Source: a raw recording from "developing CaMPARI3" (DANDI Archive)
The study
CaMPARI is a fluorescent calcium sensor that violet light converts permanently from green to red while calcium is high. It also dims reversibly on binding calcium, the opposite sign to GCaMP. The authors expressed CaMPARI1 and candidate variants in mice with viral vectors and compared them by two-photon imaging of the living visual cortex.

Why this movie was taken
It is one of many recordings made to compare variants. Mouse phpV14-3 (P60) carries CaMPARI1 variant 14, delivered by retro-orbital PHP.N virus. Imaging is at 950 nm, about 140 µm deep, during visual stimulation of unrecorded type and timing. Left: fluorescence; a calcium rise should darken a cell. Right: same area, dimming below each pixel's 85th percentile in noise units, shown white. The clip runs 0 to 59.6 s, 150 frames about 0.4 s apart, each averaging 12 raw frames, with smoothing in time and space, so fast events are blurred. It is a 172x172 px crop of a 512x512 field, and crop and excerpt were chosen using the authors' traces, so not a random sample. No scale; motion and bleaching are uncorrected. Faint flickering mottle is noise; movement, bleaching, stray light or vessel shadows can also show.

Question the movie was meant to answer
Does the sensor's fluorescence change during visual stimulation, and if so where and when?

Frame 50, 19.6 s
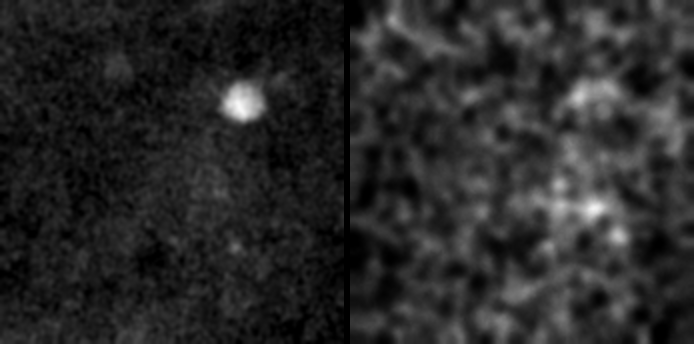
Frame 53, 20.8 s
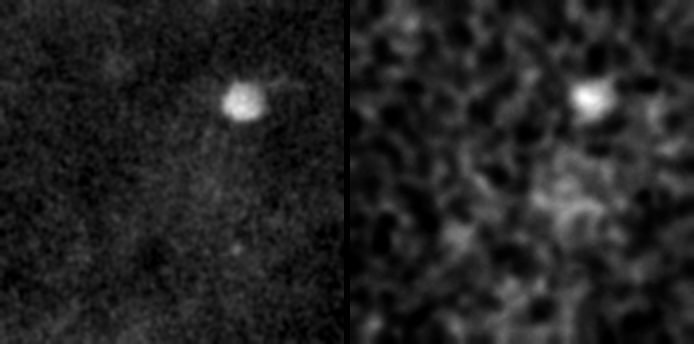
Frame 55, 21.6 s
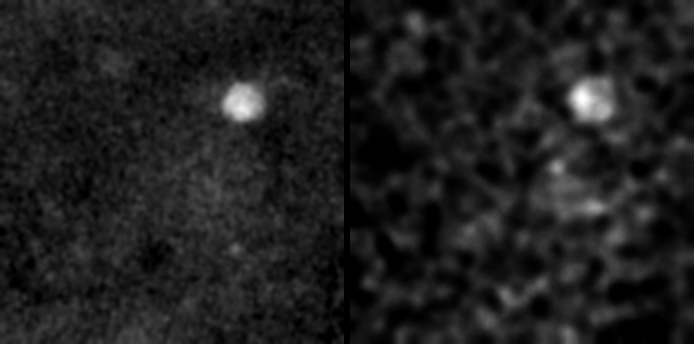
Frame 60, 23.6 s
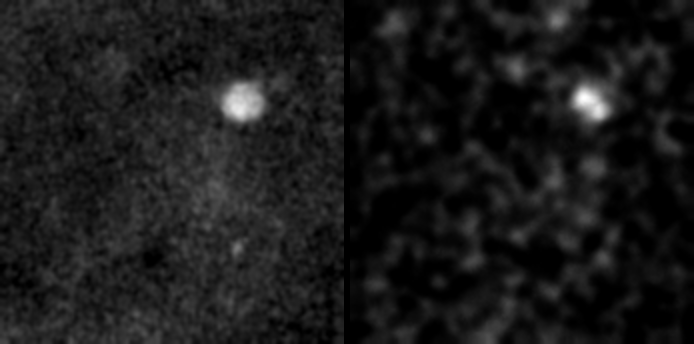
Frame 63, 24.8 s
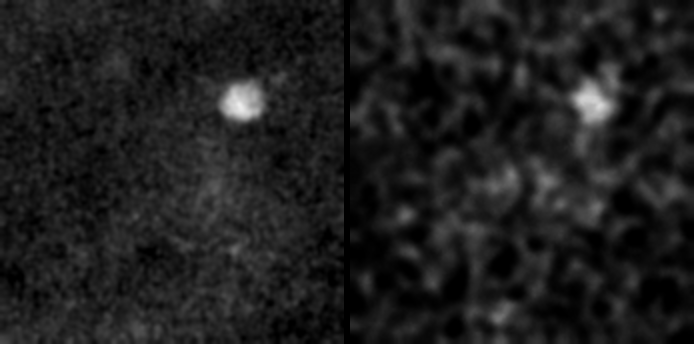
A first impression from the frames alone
A single, long, stepped dimming of the bright soma, partly out of phase with the neuropil. Seen: the soma dims from about 19.6 s, reaches about 14% by 20.4 s and 18% near 22.8 s, holds near 14% until 24.8 s and is nearly recovered by 29 s. It deepens while the surrounding tissue brightens, so lower excitation or a shadow is a poor explanation. Established: calcium binding dims CaMPARI, and purified CaMPARI1 unloads over seconds. Inference: two or more bouts of calcium entry probably underlie the steps, because a sensor that was only unloading would not dim further. This is the clearest cell-level candidate response and the direct answer to the movie's question.

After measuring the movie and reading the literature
One bright neuron dims for several seconds
One brightly labelled cell in the visual cortex of a living mouse darkened once for about six to eight seconds, as this sensor should when calcium rises, but the supposed steps are too close to the noise to show separate bursts of activity.

What cannot be tested comes first: there is no calcium-insensitive channel, no axial motion record and no stimulus log, so cause is inferred. The count is one event in one bright soma.

That soma really dims. It loses about 10% of raw fluorescence, or 16-18% after local background subtraction, is lowest at 22.8 s and regains its earlier level by about 29 s. The deficit is nine quiet-period standard deviations and exceeds all 110 control discs. Registration shifts stay below 0.4 px and do not alter its depth. The loss is 12-16% at every radius, and the halo falls where blur would raise it. The field dims 3-5% from about 16 s, and the first part of the soma's decline is shared with it. But the field is already recovering while the soma deepens, and the soma-to-field ratio of losses climbs from 1.3 to 8.2. A common gain cannot do that. A rigid axial shift is unlikely but not strictly excluded.

Calcium binding dims CaMPARI (established), so a calcium rise is the natural reading. Decay after the minimum has a time constant of 4.0 +/- 0.5 s, near the 3.4 s implied by purified CaMPARI1; that variant 14 behaves alike is inferred. Three of five other movies show cell-confined dips, nine cells with half-widths of 3.6-6.0 s; by the same measure this one is 5.6 s, so not unusually long. Two of five show no clear dip. The field leads the cell in five of the nine and lags in four, so the phase lag is not a rule.

The "steps" are not established. A single drive plus measured noise produces a second fall this large in 28-38% of simulations, and one drive has the lower BIC, 163 to 175. The test is weak for bouts about a second apart, so these remain possible.

Averaging 12 frames and 0.4 s smoothing blur about a second and cannot make this dip. Excerpting for the clearest dip inflates size and apparent frequency.

Whether vision drove it is open. The length matches 40 trials of 8 s in a similar protocol, and three of six fields fluctuate significantly near 8 s, but not this one (p=0.10) or the same mouse's other clip (p=0.99).

No CaMPARI3 paper was found. The nearest paper opened, PMC9871923, reports stimulus-period dimming of V1 neurons, median -0.105 for CaMPARI1. What is left is one further example with another variant.

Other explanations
1. Two or more discrete bouts of calcium entry (about 30%, as a sub-case of the calcium explanation). For: shoulder at 20.4-22 s; -2LL 116 vs 123. Against: BIC 175 vs 163; a single drive makes a second fall this large in 28-38% of simulations. The test is weak: two simulated bouts 2.5 s apart give a median fall of 24.4 against a single-drive 95% limit of 22-23, and closer bouts (1.2 s gap) would usually be missed (median 16.6). Two close bouts are thus neither shown nor excluded.
2. Common excitation loss, shadow or stray light (about 5%). For: the field dims 3-5% too, its drop scales with local brightness, and with an unknown offset near 168-190 fractional losses could match at one moment. Against: the loss ratio changes sixfold and the minima are 2.8 s apart.
3. Axial movement or focus (about 10%). Against: loss is 12-16% at every radius, the halo falls instead of rising, width is stable, dim cell and bright dot do not change (residuals -0.3 and +0.6 units). A rigid z-shift of a uniformly filled cell is not strictly excluded.
4. pH, haemodynamic or photophysical dimming (about 5%). A vessel shadow should affect nearby tissue too. pH is untestable here.
5. Noise or processing (<1%): 9 SD; averaging and 0.4 s smoothing span about 1 s.

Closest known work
Nearest: PMC9871923 (opened). CaMPARI1 vs CaMPARI2 in mouse V1, green signal at 950 nm, 30 frames/s, 512x512. Same: some neurons dim during drifting gratings; median peak -0.105 for CaMPARI1; the Figure 4A caption says example traces are shown (figure not viewed). Differs: locally injected AAV1 CaMPARI1, not systemic variant 14; trial-based. Left as new: only one more example, with an untested variant; nothing in kind.
PMC6202339 (opened): CaMPARI1 koff 0.29 per s; CaMPARI2 responses of individual V1 neurons (Fig. 4b caption). Same kind of response, different sensor version.
PMC10570384 (opened): CaMPARI2 mapping in mouse cortex by photoconversion; no comparable trace in passages read.
PMC4537103 (not opened; abstract only): V1 rebound depolarization after brief flashes; a distant lead.

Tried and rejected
Field-gain correction from quiet periods: weakly determined (gain 0.5-0.7, intervals from -0.2 to 1.8), so conclusions rest on timing and changing ratio. Brightness-vs-drop regression for detector offset (x-intercept 176-192): too noisy; a pure gain predicts soma falls of 51 and 34 units in two windows against 19 and 41 observed. Exponential fit with free baseline did not converge usefully; fixed baseline did. Assigning the event to a trial by 8-s folding: not possible. Two-bout model: not favoured, but the test has low power for close bouts. "Unusually long" dip: rejected, 5.6 s by the common measure.

